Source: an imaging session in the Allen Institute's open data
# Inhibitory neurons of mouse visual cortex that quieten when gratings are strong and fast

Cortical inhibition is often pictured as a brake that presses harder as sensory input grows. In the upper layers of this mouse's primary visual cortex, most inhibitory neurons did the opposite. They were busiest during a long spell of plain grey or when the screen carried a very faint pattern. A strong, fast-moving grating pushed 82% of them down and raised only 5%.

The speed of the grating also shaped the second after it vanished. A fast grating suppressed the cells deeply, but they began to rebound at once. A slow one suppressed them mildly, left them low, and set the population ringing at about 4 Hz. Even the cells' response to the animal's own steps depended on what it had been watching.

## The circuit and the experiment

Other work divides cortical inhibitory neurons into a few families. Parvalbumin (PV) cells inhibit the bodies of excitatory neurons, and somatostatin (SST) cells inhibit their dendrites. Cells expressing vasoactive intestinal peptide (VIP) mainly inhibit SST cells, which inhibit them in return. Neurogliaform cells, common in layer 1, spread slow inhibition over their surroundings. With full-screen gratings drifting at 1 Hz, VIP cells prefer low contrast and are suppressed by high contrast, while SST cells prefer high contrast (Millman et al., 2020, eLife).

Here the calcium indicator jGCaMP8s was targeted to inhibitory neurons of all families in one six-month-old male mouse. The recording therefore shows how the inhibitory population divides its work, but any family name given to a cell is a guess. Eight planes, each 400 µm across, were imaged together about 9.5 times a second. They lay 43 to 340 µm deep, from layer 1 to roughly the top of layer 4. Of 562 cell bodies, 437 had a clear signal and lay away from the image edge, and these are the cells described. None appeared to be the same neuron seen in two planes.

The head-fixed mouse watched passively for about an hour, with no task or reward. It saw 1,093 gratings, each drifting in one of eight directions for 2 s, followed by 1 s of grey. In one kind of block, contrast ranged from 5 to 80% at a drift rate of 1 Hz, meaning one stripe cycle per second. In the other, drift rate ranged from 1 to 15 Hz at 80% contrast. Each block ran twice, with six minutes of grey at the midpoint, and 27 trials were left blank. The logged stimulus times ran 20 s early and were corrected against the responses. Which grating was which was inferred from their numbering and the orderly tuning it produced.

Activity is given as percent fluorescence above each cell's baseline, and changes as percentage points. The baseline is a reference level and does not mean silence.

## Contrast and speed both turn the population down

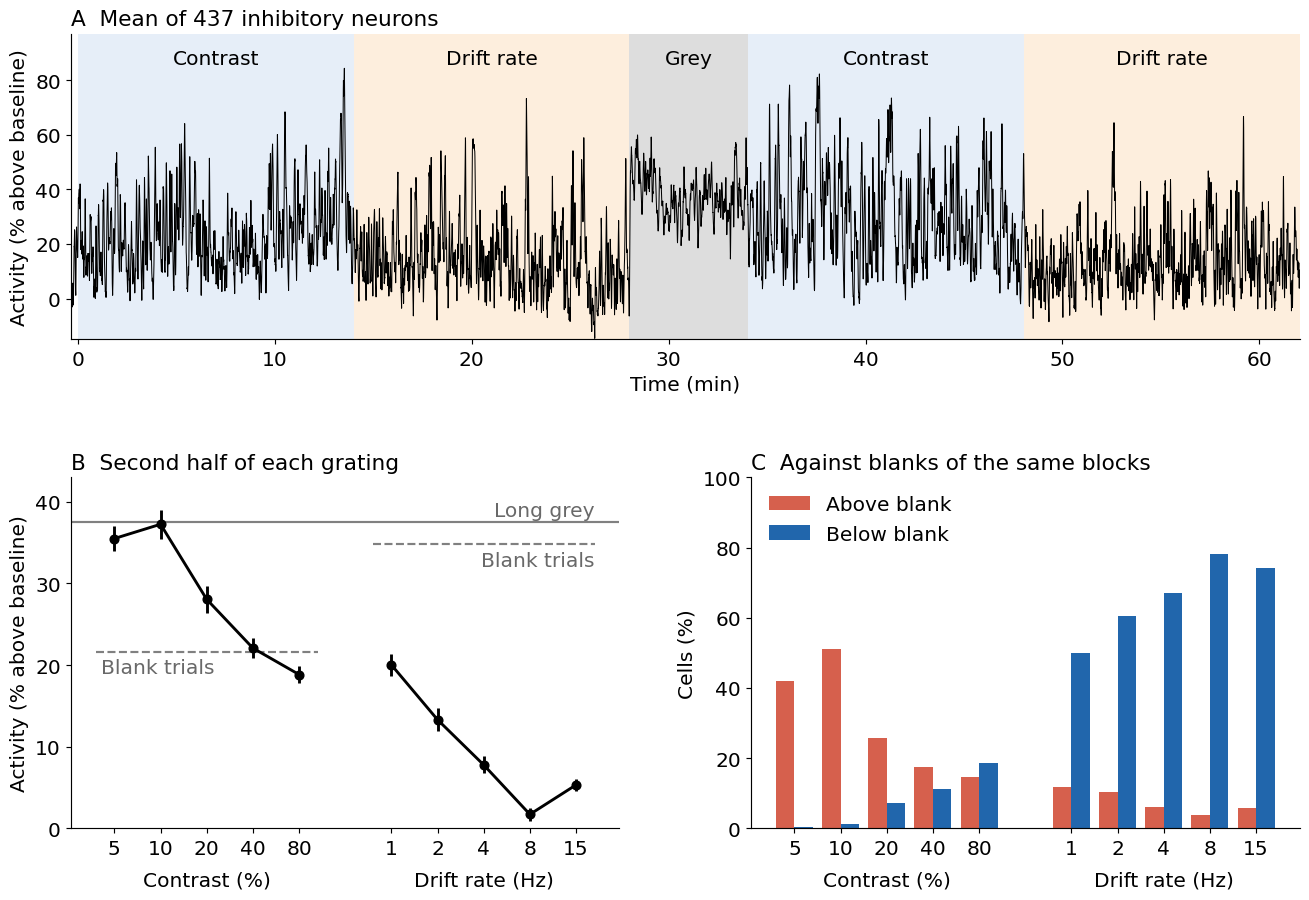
During the long grey period the population sat at about 37% above baseline (panel A), although it had been much lower in the 20 s before the first grating. It matched the long grey during the second half of faint gratings, with 35% at the lowest contrast and 37% at the next. It then fell to 28%, 22% and 19% as contrast doubled three more times (panel B). Between the lowest and highest contrast, 338 cells lost activity and 46 gained it.

Faster drift took the population further down, from 20% at 1 Hz to 13% at 2 Hz, 8% at 4 Hz and 2% at 8 Hz. It recovered slightly, to 6%, at 15 Hz. At 8 Hz, 359 of the 437 cells were reliably less active than on blank trials and 24 were more active. The median cell was 27% dimmer than during the long grey. Suppression reached every depth, taking in 93% of cells in the shallowest plane and 72% in the deepest.

The effect repeated in both halves of the session and persisted when the mouse stood still. It also belonged to the cell bodies. With the glow of the surrounding mesh of axons and dendrites, the neuropil, subtracted in full, 358 cells remained suppressed.

Blank trials averaged 22% in contrast blocks but 35% in drift-rate blocks. Against the blanks of its own blocks (panel C), the 8 Hz grating still suppressed 78% of cells, whereas the 80% contrast 1 Hz grating suppressed 19% in one setting and 50% in the other. The two faintest gratings raised 42 and 51% of cells, so the fall with contrast partly reflects drive from faint patterns.

VIP cells are known to behave this way, but they are a minority of inhibitory neurons and are unlikely to account for four cells in five. Several families probably share the suppression. One possible mechanism is a loss of excitatory drive. In a model network whose strong recurrent excitation is held stable by inhibition, enlarging a stimulus lowers excitation and inhibition together (Obeid and Miller, 2025, eNeuro). Size was not varied here and excitatory cells were not recorded, so this remains an interpretation.

## Cells rebound after fast gratings but stay low after slow ones

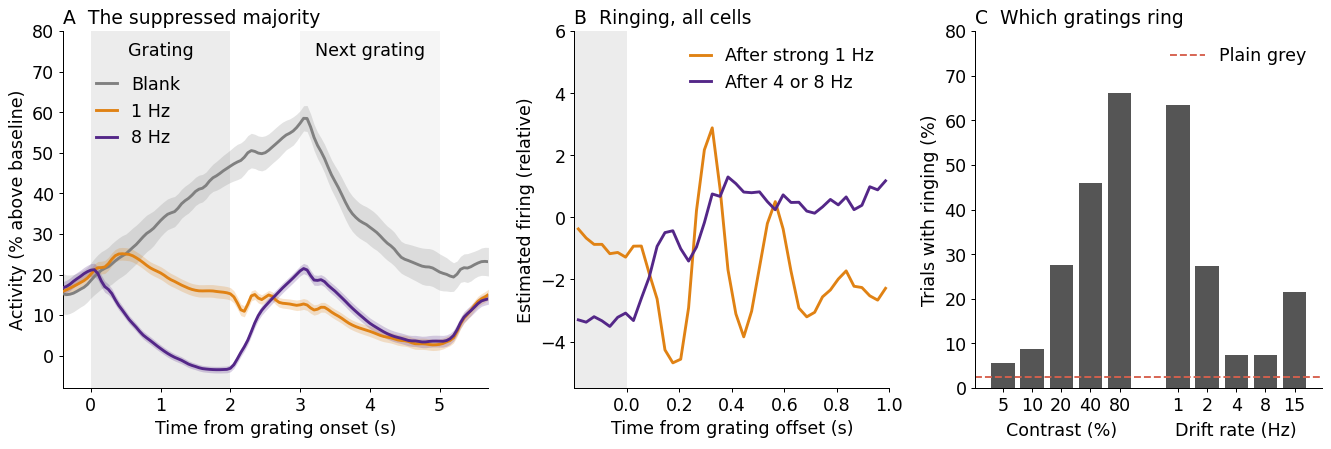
The suppressed majority followed two different time courses (panel A). At 8 Hz, its activity began to fall within about 0.15 s and ended 3% below baseline. Less than a second after the grating disappeared, it had climbed back to 18% above baseline, still well short of its 44% on the long grey.

At 1 Hz the same cells kept rising for about half a second, as they did on blank trials, and then sagged to 16%. When the grating disappeared they stayed low, at 13%. The two curves therefore crossed, and for a moment the stimulus that had suppressed the cells more left them more active. The crossing appeared in both halves of the session and on trials without movement, although full neuropil subtraction shrank it. Slow decay of the calcium signal cannot produce such a reversal.

Strong gratings also left a longer depression, whether slow or fast. Activity after an 80% contrast grating was still 9 points lower than after a 5% grating 3.5 s later, by which time the next stimulus had come and gone. At that delay the cells stood at 12% after both 1 and 8 Hz gratings, against 22% after a blank. The one-second gaps in this experiment were thus never a resting state.

The shallowest cells were the slowest to come back. Just under a second after gratings of 4 to 15 Hz, suppressed cells at 43 µm had recovered a median 31% of the way to their grey-screen level. Deeper cells had recovered 55%, including those at 82 µm, which probably also lay in layer 1. Slower calcium handling in the shallowest cells could contribute to this gap.

Two processes would explain the crossing. Fast gratings may withdraw drive, or add inhibition, in a way that starts to lift as soon as they end. Slow gratings may engage the cortex strongly enough to leave adaptation or synaptic depression that delays recovery. Neither process was measured directly.

## The end of a slow grating makes the population ring

When a 1 Hz grating of 40 or 80% contrast vanished, the cells went through a damped oscillation at 3.8 Hz (panel B of the same figure). Their firing, estimated from the rises in calcium, dipped at about 0.18 s and peaked at about 0.32, 0.57 and 0.83 s. The average swing faded with a time constant of 0.35 s. The frequency was nearly the same in the two halves of the session, 3.8 and 3.9 Hz. A weaker rhythm near 4 Hz, with no fixed timing, was sometimes already running during the grating, so the offset strengthened and aligned it.

Two thirds of the cells, 288 of 437, took part reliably in phase, and only three ran in the opposite phase. The neuropil rang too, and with it subtracted in full about 200 cells still took part. The eight planes reached the first peak within about 15 ms of one another. Ringing was detectable on 55% of these trials, by a criterion that plain grey met 2.5% of the time. It grew with contrast and nearly vanished after 4 and 8 Hz gratings (panel C). A grating drifting at the circuit's own ringing frequency thus left almost no ringing behind, so the rhythm is no echo of the stimulus.

Movement halved the oscillation, which argues against shaking of the brain as its source. Ringing also did not explain the lingering depression, since from the same starting level, trials that rang ended no lower than trials that did not.

Electrical recordings in mouse visual cortex have found stimulus-locked rhythms near 5 Hz, which are promoted by familiarity and stronger in immobile animals (Gao et al., 2021, Journal of Neuroscience). The ringing may be a related phenomenon, seen across hundreds of inhibitory cells. A pause followed by rebounds suggests a loop between thalamus and cortex, but its origin cannot be located here. How familiar these gratings were to this mouse is unknown.

## Two small groups go against the majority

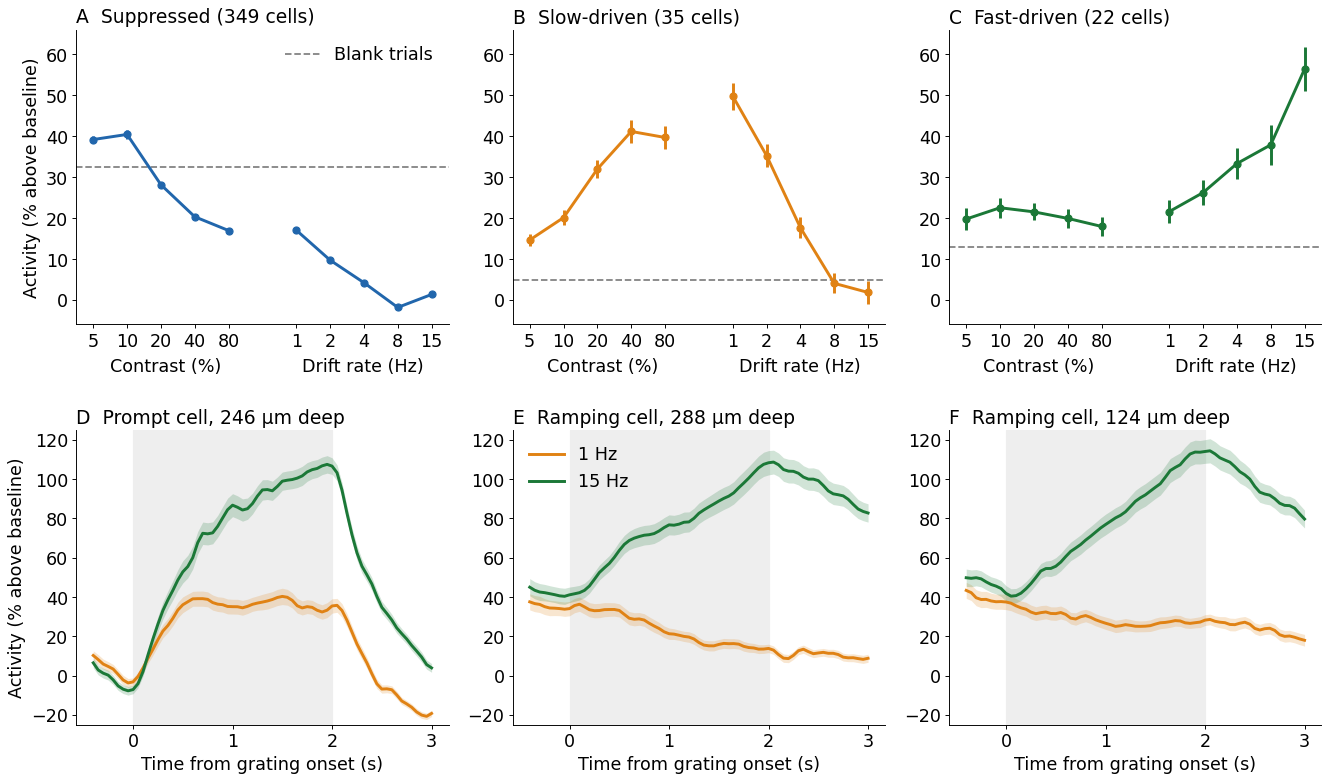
Beside the 349 cells that were simply suppressed (panel A) stood two driven groups. Another 31 cells fitted none of these descriptions, and the borders between groups were gradual.

Thirty-five slow-driven cells, 8% of the total, were quiet on grey and grew more active with contrast (panel B). They reached 50% above baseline at 1 Hz but only 4% at 8 Hz, their blank-trial level. All but one showed this fall with speed. They largely stayed out of the ringing, swinging about a third as much as the majority. They were commonest in the deepest plane, at 9 of 46 cells, but six lay only 82 µm down. Their contrast preference suggests SST cells, though it is less secure than the majority's. Without neuropil subtraction, 23 still rose above blank, but only eight preferred high contrast and about as many preferred low.

It is tempting to think that these cells silence the rest, as SST cells can silence VIP cells. Two observations count against this being the whole explanation. They were undriven at 8 Hz, just when suppression was deepest. And across repeats of a slow grating the two groups did not move in opposition: they correlated at about 0.3 overall and only about 0.1 to 0.2 in the still mouse. Whatever suppresses the population at high speeds, it is unlikely to be these cells.

Twenty-two fast-driven cells, 5% of the total, climbed from 22% at 1 Hz to 56% at 15 Hz (panel C). None lay in the shallowest plane. The preference for speed was stable: all 38 cells that favoured 15 Hz over 1 Hz in the first half of the session, a looser criterion, did so again in the second.

The most unusual neurons of the session were in this group. Two at 246 µm responded to gratings at every speed, and the one in panel D switched off promptly when the grating ended. Three others, at 124 and 288 µm, were unmoved or suppressed by slow gratings but ramped upward for the whole two seconds of a 15 Hz grating. The two in panels E and F climbed from about 45% to over 100% and remained high a second later. The responses of all five were visible without neuropil subtraction and while the mouse was still.

The prompt cells might receive fast thalamic input. The ramping cells might be gradually released from inhibition as their neighbours fall quiet, or might fire steadily while calcium accumulates, since their signals also decayed slowly. These ideas are guesses. As a group, the fast-driven cells were most active at 15 Hz, where the majority's suppression had begun to ease, so they do not mirror it exactly either.

## Suppressed cells still signal direction

A cell that is turned down can still carry information. With strong, slow gratings, the activity of 348 cells, or 80%, depended on the direction of drift. The dependence was usually weak. Direction explained a median 6% of trial-to-trial variance in suppressed cells, against 19% in slow-driven cells.

Together these weak biases were informative. The suppressed cells alone identified which of eight directions had been shown on 71% of held-out trials at just 5% contrast, where chance is 12.5%. They reached 78 to 95% with strong 1 Hz gratings, depending on the block, and fell to 40% at 8 Hz. The faintest gratings were therefore well represented. The probable source is each inhibitory cell's slightly uneven sample of tuned excitatory neighbours, although unmeasured eye movements could contribute.

VIP cells are reported to favour front-to-back motion at low contrast (Millman et al., 2020). The suppressed cells here also favoured one direction at low contrast, but reliably so only in the second half of the session.

## A step counts for more among gratings than on grey

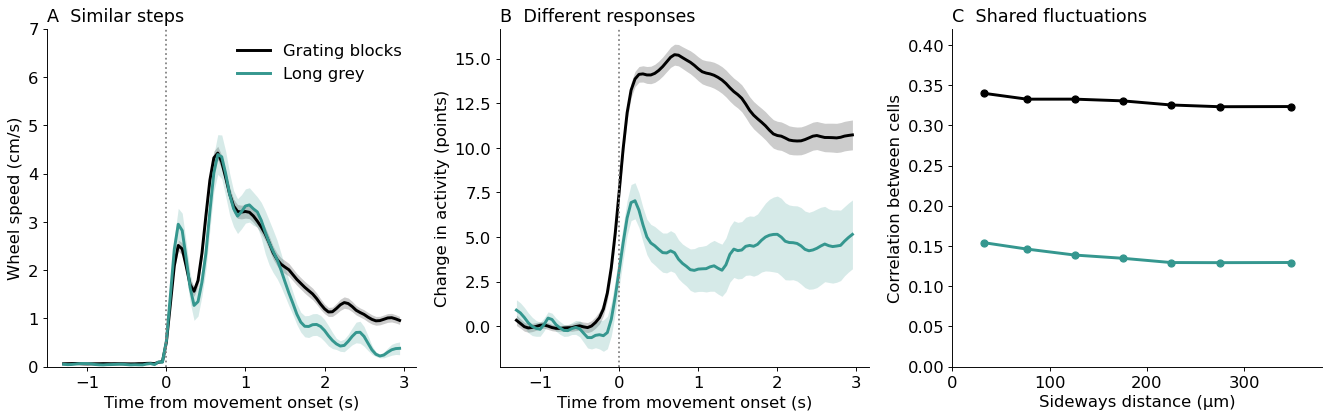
This mouse never settled into a run. It took short bouts of steps, typically lasting 1.5 s, peaking near 7 cm/s and recurring every 5 to 6 s. Across 309 bouts that began from rest, 90% of the cells increased their activity beyond what the stimulus predicted, and 11 cells decreased it.

The population gave little warning. Its activity was flat during the preceding second, began to rise 0.1 to 0.2 s before the wheel turned, and was about halfway to its plateau when the wheel started. So short a lead could reflect a motor or arousal signal, or simply a shift of posture before the step.

The steps were nearly identical on grey and among gratings (panel A), but their effect was not (panel B). Activity rose by 14 points during grating blocks and by only 4 points during the long grey, which contained 29 bouts. A ceiling is unlikely to be the whole explanation, because steps that began from equally high activity during grating blocks still added 12 points. Steps in the grating periods just before and after the grey added 16, which argues against slow drift. The grating mattered too: steps added about 15 points at 1 to 2 Hz but 9 at faster rates.

Movement effects on inhibitory cells are known to differ between darkness and visual stimulation (Pakan et al., 2016, eLife). Here they differed between lit conditions. Arousal may amplify visual drive, or briefly lift the depression that gratings leave behind. There was only one long grey period, however, and an unnoticed change in alertness during it cannot be excluded.

## The cells fluctuate together more among gratings

Beyond their average responses, the cells waxed and waned together from trial to trial. The mean correlation between two cells was 0.33 during gratings, even the faintest, and only 0.14 on the long grey (panel C). Each of eight equally long stretches of gratings exceeded the grey value, ranging from 0.26 to 0.42. Steps were only part of the source, since with the mouse still the correlation was 0.25 among gratings and 0.12 on grey.

Sideways distance barely mattered. Cells in different planes correlated at 0.34 when offset by less than 50 µm and at 0.32 when offset by more than 300 µm. Depth mattered somewhat more, with correlations falling from 0.35 between neighbouring planes to 0.29 between planes over 190 µm apart. Function mattered most. Suppressed cells correlated at 0.42 with one another and at only 0.11 with slow-driven cells.

Direction preferences showed just a trace of local order. The tuning curves of cells offset by less than 50 µm correlated at 0.04, against −0.02 for distant cells. That difference exceeded chance but was tiny beside the 0.64 by which a cell matched itself across the session.

The likeliest picture is a broad common input, probably tied to arousal, that reaches the suppressed cells across the whole field and has its greatest effect while gratings are being shown. In this one mouse, the level of most inhibitory neurons followed the present grating, the previous one and the animal's movements, while about one cell in eight belonged to the groups that strong gratings drove. Molecular identification of the same cells would show whether those few are distinct types.

